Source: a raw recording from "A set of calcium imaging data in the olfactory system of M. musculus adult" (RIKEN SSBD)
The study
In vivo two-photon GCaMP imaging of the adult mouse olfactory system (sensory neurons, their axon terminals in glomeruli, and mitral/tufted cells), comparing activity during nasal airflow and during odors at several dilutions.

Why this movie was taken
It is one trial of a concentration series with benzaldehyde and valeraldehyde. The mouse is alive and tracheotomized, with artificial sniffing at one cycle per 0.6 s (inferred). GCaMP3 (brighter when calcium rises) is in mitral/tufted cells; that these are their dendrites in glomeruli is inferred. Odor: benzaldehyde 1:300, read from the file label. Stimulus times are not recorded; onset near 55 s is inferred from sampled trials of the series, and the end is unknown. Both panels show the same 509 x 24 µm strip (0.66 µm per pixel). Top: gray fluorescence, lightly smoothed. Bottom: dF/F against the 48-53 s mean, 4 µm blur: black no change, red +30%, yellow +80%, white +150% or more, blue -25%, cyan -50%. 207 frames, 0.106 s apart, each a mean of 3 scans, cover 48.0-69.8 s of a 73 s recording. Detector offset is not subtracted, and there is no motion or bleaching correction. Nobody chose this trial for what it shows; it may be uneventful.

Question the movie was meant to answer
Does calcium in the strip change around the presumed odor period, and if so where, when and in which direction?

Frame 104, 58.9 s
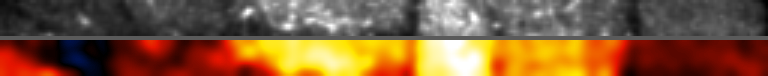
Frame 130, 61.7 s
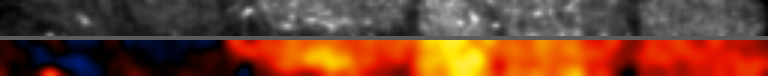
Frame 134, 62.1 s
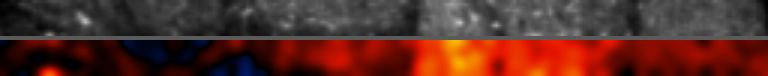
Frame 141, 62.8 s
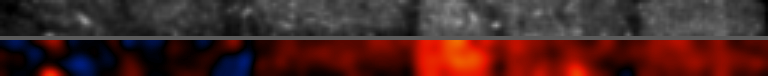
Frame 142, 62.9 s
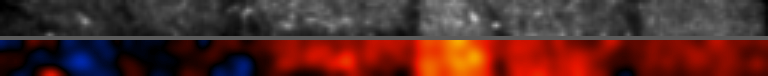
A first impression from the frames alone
The long plateau is concentrated in one side of the glomerulus and in a few discrete structures, not spread evenly over the tufts. Early in the response the second glomerulus lights up across almost its full 50 µm. From about 59 s two compact bright structures stand out in raw GCaMP3 near the border with its neighbour. They were not distinguishable before odor, and they stay visible to the end. In the late frames (about 61.7-69.8 s) dF/F is clearly higher in that half, often as a ring or C shape around a less responsive centre, while the other half is lower but still raised. Established knowledge: tufts of several mitral, tufted and external tufted cells share a glomerulus and are coupled by glutamate and gap junctions. Inference: a subset of cells or thick dendrites may hold the 14 s plateau, so the persistence would belong to certain cells rather than to the whole input channel. A focus change that brought these structures into view could contribute.

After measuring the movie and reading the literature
Lingering odor signal fills nearly the whole glomerulus
After benzaldehyde, one scent-processing unit in a mouse's brain stays active for many seconds almost as a whole; one side and two bright spots fade slightly more slowly in three of three trials, but they do not carry the lasting signal alone.

Tests that could not be run come first: there is no structural channel, z-stack or sparse label, so axial drift and the identity of the bright structures are untested. All evidence is one glomerulus in one mouse.

The first reader saw the long benzaldehyde plateau of the second glomerulus as sitting on one side and in two bright structures, and proposed that certain cells hold it. The picture is partly there; the reading does not hold.

At 1:300 the right half has the higher late dF/F (0.91 vs 0.70) and the two structures about 1.3. But the larger structure is visible before odor in 5 of 5 trials; the smaller is not clearly separable then. The ring is already in the pulse: pulse and late maps correlate at 0.74-0.85.

One shared time course explains 98.8-99.1% of the variance within the glomerulus in 3 of 3 plateau trials. The same analysis would have given 82-90% had only one half or only the two structures held the plateau. The left half keeps 29% of its peak, the right 36%. The plateau is a property of the whole glomerulus.

A smaller effect remains. From pulse to late window the right/left ratio grows by 19, 13 and 11% at 1:300, 1:900 and 1:2700, more than random splits in 3 of 3, and by 11, 7 and 7% with the structures masked. Sister output cells with different decay could do this; such diversity is published for identified cells.

Several measurements go against that biological cause. Sniff-locked amplitude does not become more right-sided at 1:300 or 1:2700. Stricter removal of bright pixels cuts the effect to 15, 8 and 8%. Brightness-matched halves tie in one quintile each at 1:900 and 1:2700. The fading left neighbour accounts for part of the late residual. In the 1:100 benzaldehyde trial, baseline shifts of +9% on the left and -12% in the small structure appear after the response, and a neighbouring glomerulus's halves change by up to 14%. Drift, optical mixing and cell diversity cannot be separated.

Processing: the movie is 8-bit, smoothed, averaged over three scans at 2 µm native pixels, with fixed contrast and an unknown black point, and only 48-69.8 s is kept. The color panel's 4 µm blur makes blobs and C shapes look more coherent. Clipping raises late/peak in the brightest structure. Averaging and excerpting could not create the 5-of-5 baseline structure, but could contribute to the small residual.

The source paper was not found. Real texture, a mild kinetic residual of open cause, ordinary biology.

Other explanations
A. A subset holds the plateau alone (first reader), about 3%. Against: simulations, left half at 29% of peak.
B. A subset decays modestly more slowly on a shared plateau, about 25-30% as cause of the residual. For: 3 of 3 trials; survives masking A and B and stricter clipping. Against: sniff-locked R/L at 1:300 is no higher late (1.11 [1.07-1.16]) than in the pulse (1.12 [0.96-1.22]) and is 1.00 [0.95-1.10] at 1:2700; only 1:900 rises (0.86 to 1.11, wide interval).
C. Light from the fading left neighbour, about 25%. For: adding it shrinks the late residual of the left half from -0.019 to -0.007 (1:300), -0.020 to -0.004 (1:900), -0.018 to -0.010 (1:2700). Against: the pulse residual at 1:300 stays (0.032 to 0.028), the neighbour barely responds at 1:2700 (0.03), and weights near 0.6 are too large for bleed.
D. Focus or tissue drift, about 30%. For: in Bz 1:100, after the response, the left half sits at +9% of baseline, right 0%, A -12%, and structure contrast falls below baseline (A 0.96 vs 1.14): local drift of a size that matters, though in the opposite direction. The third glomerulus's halves also change by 0, -5 and +14%. Against: the same direction in 3 of 3; lateral shifts of 0.4-0.5 displayed pixel change R/L by at most 4%, measured shift in the window with this glomerulus being 0.3-0.4. Axial drift is not measurable.
E. Clipping or amplitude nonlinearity: lowers the residual to 8-15% when strict. Brightness-matched right exceeds left clearly in 5 of 5 quintiles at 1:300 and 4 of 5 at 1:900 (lowest quintile 0.571 left, 0.566 right) and 4 of 5 at 1:2700 (one tied, 0.591 vs 0.593). Partial contributor.

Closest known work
Nearest: PMC6597857 (opened, passages). Sister tufted and periglomerular cells of one glomerulus differ in onset, rise and duration in vivo. Same: temporal differences within one glomerulus. Differs: identified somata, single inhalations, no post-odor plateau. What would be new: a spatial difference in tuft persistence after odor, if biological.
PMC5890244 (opened, passages): sister mitral/tufted cells of the M72 glomerulus respond diversely to most ligands, alike to the strongest. Differs: cells in awake mice, not tuft imaging.
PMC8059884 (opened, passages): glutamate input to tufts can stay raised after odor offset; sniff coherence falls with concentration. Differs: whole-glomerulus signals.
PMC6175855 (opened, passages): single-glomerulus neuropil, mainly axonal input. Differs: input side.
PMC8270923 (not opened; abstract opening): different presynaptic patterns within single Xenopus glomeruli. Differs: axons, larval frog.

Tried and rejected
Plateau held by one half or by A and B only: rejected against simulated positive controls. B entering by focal movement: present at baseline in 5 of 5. Lateral motion alone: at most 4%. Clipping alone: residual falls to 8-15% but stays. Top vs bottom split as placebo: changes by +2, -1, +2%. Left-neighbour halves as placebo: unusable late, signal near zero. R/L in Val 1:100 after 58 s (1.56-1.59) and in 1:2700 after 67 s rest on tiny signals. Not runnable: axial drift, dendrite identity, sparse labelling, a second mouse.

